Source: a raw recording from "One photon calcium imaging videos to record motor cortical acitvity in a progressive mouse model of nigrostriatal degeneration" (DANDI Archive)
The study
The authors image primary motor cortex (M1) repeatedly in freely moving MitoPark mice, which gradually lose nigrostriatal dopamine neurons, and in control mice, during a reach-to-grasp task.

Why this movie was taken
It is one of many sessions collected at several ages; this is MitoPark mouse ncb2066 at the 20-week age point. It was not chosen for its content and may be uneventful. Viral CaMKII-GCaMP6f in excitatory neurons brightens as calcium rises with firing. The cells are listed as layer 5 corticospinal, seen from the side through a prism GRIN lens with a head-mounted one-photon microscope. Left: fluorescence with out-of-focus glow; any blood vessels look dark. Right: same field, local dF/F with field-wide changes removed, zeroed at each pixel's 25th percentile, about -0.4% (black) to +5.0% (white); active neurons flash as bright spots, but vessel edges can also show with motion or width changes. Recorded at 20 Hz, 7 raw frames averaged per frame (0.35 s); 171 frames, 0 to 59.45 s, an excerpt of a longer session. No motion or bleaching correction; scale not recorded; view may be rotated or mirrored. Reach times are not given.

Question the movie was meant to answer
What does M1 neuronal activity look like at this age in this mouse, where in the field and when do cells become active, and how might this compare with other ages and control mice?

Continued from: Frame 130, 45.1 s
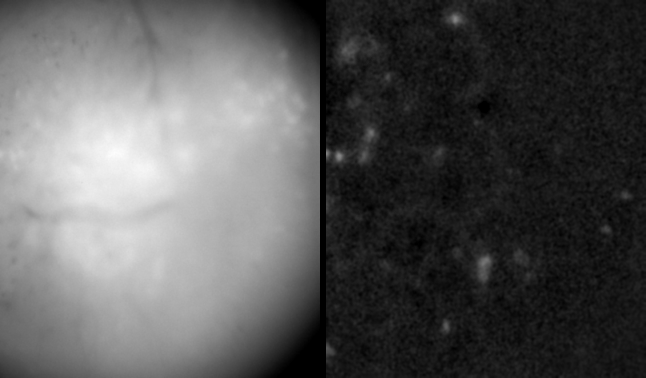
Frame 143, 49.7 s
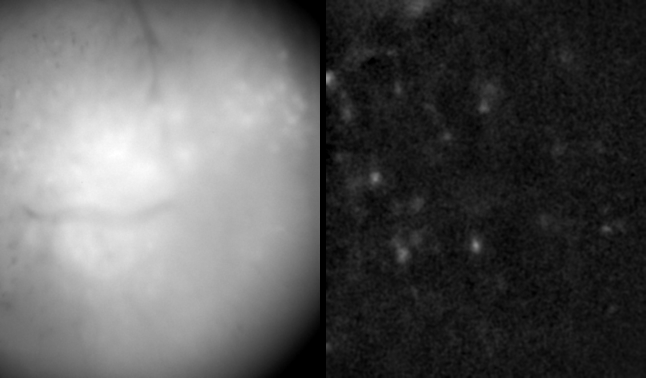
M1 stays in its sparse mode, with a few moderate firers replacing one another and no field-wide recruitment. The margin cell and the elongated signal below the transverse vessel fade early. Inward of the margin, the hazy activity shifts between adjoining bodies and peaks near 46.2 s. A compact neuron farther out is brightest at 47.6 s, then halves in under a second, which fits one short burst followed by ordinary calcium clearance.

Over the transverse vessel's far end, a hazy signal at 47.6 s sharpens into one soma by 48.6-49.0 s and dims only slowly afterward. That soma probably keeps spiking while an overlapping neighbour or neuropil quiets. Below the vessel, two separated neurons emerge together at 49.0 s and strengthen by 49.7 s, so shared input is possible. One quieter-side cell flares briefly near 45.8-46.5 s, while another stays weakly active.

The dark spot at the descending vessel's end is gone by 45.8 s, supporting a transient vessel change. Spots there afterward may be cells, but a line along the vessel at 49.0 s suggests motion or width change contributes.

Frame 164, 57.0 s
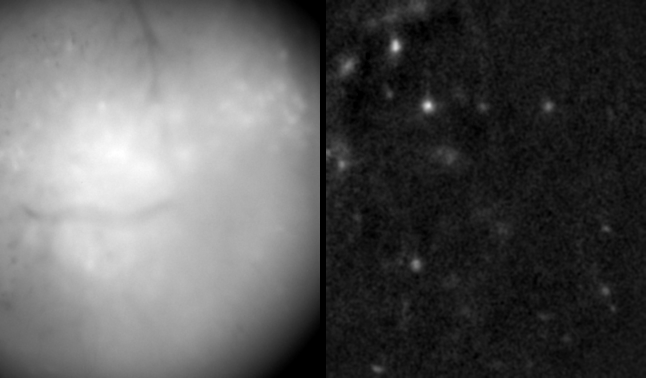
M1 leaves its sparse mode for a brief, local recruitment around the transverse vessel, then activity moves toward the far-out region near the field margin. From about 50.4 s, neurons just below the vessel brighten with several compact cells along it and a small group far out on the quieter side, peaking near 51 s. The neuron under the vessel is the long firer of the first 14 s and of 24-30 s, now recruited a third time. This near-simultaneous rise could reflect shared input, but most cells along the vessel fade by 52.1 s. The group below it lasts longer, accompanied by a thin process extending away from the vessel until 53.2 s, probably a dendrite.

As that group quiets, a far-out compact neuron fires intensely at 53.2 s, then dims to reveal an adjoining body. After a lull, the compact neuron that led the far-out cluster around 30 s re-enters and is bright at 56.0-57.0 s. A cell nearer the descending vessel, modestly active at 50.8 s and then quiet, fires much harder by 57.0 s. All three strong bursts also emerge in raw fluorescence, favouring calcium over motion. The hazy tail at 56.0 s could be neuropil or slight movement; no reach can be inferred.

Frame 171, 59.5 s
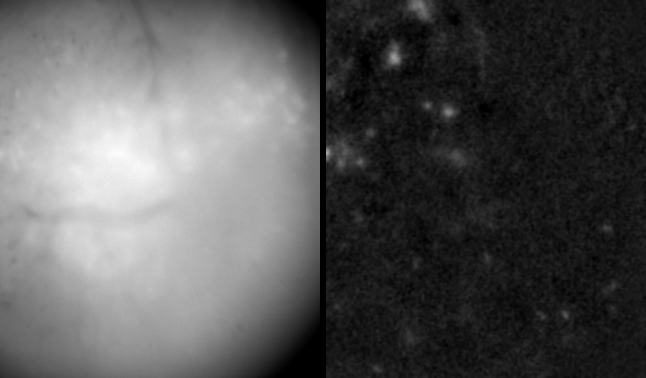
M1 ends the excerpt in its sparse mode, with local handovers between neighbours rather than a new shared recruitment. The strongly firing neuron nearer the descending vessel dims steadily from 57.4 s, and a neighbour on its vessel-facing side emerges by 58.8 s and overtakes it by 59.1 s. Both somata are visible together, so a second cell has fired rather than one cell moving. Farther out, activity similarly passes from one body to an adjoining one, although their overlap leaves slight movement as a contributor.

At the margin above the transverse vessel, one neuron bursts near 57.4-57.7 s, then weaker firing spreads among several bodies amid haze, probably deeper cells or neuropil. The neuron below that vessel fades, and a quieter-side cell fires briefly near 58.8 s. A faint line beside the descending vessel probably reflects motion or width change.

Across this minute, firing is sparse and staggered, with occasional broader recruitment; attributing that pattern to dopamine loss would require control mice, other ages and reach times.

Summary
Motor cortex excitatory neurons, listed as layer 5 corticospinal, turn synaptic input into spikes. GCaMP6f reports the calcium that follows, with a decay that blurs individual spikes. Over this minute, M1 fires sparsely, with a changing set of cells active against a mostly quiet field. From a scattered start (0 s), cells recruited near 6.3 s give way to two long-firing neurons above and below the transverse vessel (8-10.5 s), which dim together by 14 s. The upper one re-enters alone at 17.1-17.8 s, the lower one alone at about 24-30 s and again at 51 s. Activity thins by 22 s, broadens from 22.4 s and breaks into a staggered relay through about 31 s. Firing next concentrates in a far-out cluster (31-36.7 s) and at the field margin, where one cell stays active from 22.7 to about 45 s. Afterwards activity is weaker: strongly active cells per moment drop from seven to ten before 40 s to about three. Many apparent newcomers are earlier cells returning; one far-out neuron bursts at least nine times between 4 and 37 s. Signals usually take about 1.3 s to halve, so only plateaus and clearly slower declines argue for continued or dwindling spiking.

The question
Partly answered. The movie shows where and when cells become active: nearly nine-tenths of the fluorescence change lies in the half crossed by the transverse vessel and toward the near margin, with fewer, usually weaker events on the quieter side. The 10.5 s frame shows two dominant neurons, 24.8 s broad recruitment, 36.7 s sparse firing with local hot spots, and 59.5 s sparse activity. Uneven expression or focus could contribute to this map, and field-wide changes were removed, so common activity may be underestimated. A minute from the same field at 16 weeks looks similarly sparse (median six strongly active cells per moment, against seven here), and a minute from one control mouse at 20 weeks shows nine in a different field. Single excerpts cannot separate age or dopamine loss from expression, optics and behaviour, and whether the pattern accompanies reaching needs reach times.

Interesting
1. Neurons that start together stop independently and return alone. The 6.3 s and 22.4-23.4 s groups diverge, and the two long firers come back at different times. Onset times across this minute are not more clustered than when each cell's onsets are jittered by a few seconds, so shared input is not established; separate inputs or intrinsic excitability may suffice. Moderately sure of the pattern, unsure of the cause. Test with longer recordings aligned to reaches.

2. Some thin processes are probably dendrites and some are not. The tapered neuron's process rises with its soma and outlasts the soma's peak (22.7-26.6 s), as a dendrite could. The stub beside the lower long firer fades while that cell climbs to its maximum (7.3-8.7 s), and the branch at 5.6 s stays dark in that neuron's stronger second burst, so both are more likely neighbours. Moderately sure. Test with sparse labelling and two-photon imaging.

3. The far-edge cluster is bright in raw fluorescence yet rarely fires strongly, with modest events near 2.4 s and 26-31 s. It is already bright at 16 weeks, when some of its cells fired more strongly, so it is not a new feature of this age. Strong expression, high resting calcium or long-term unhealthy cells could explain it. Low certainty. Test with a calcium-independent co-label and histology, in controls too.

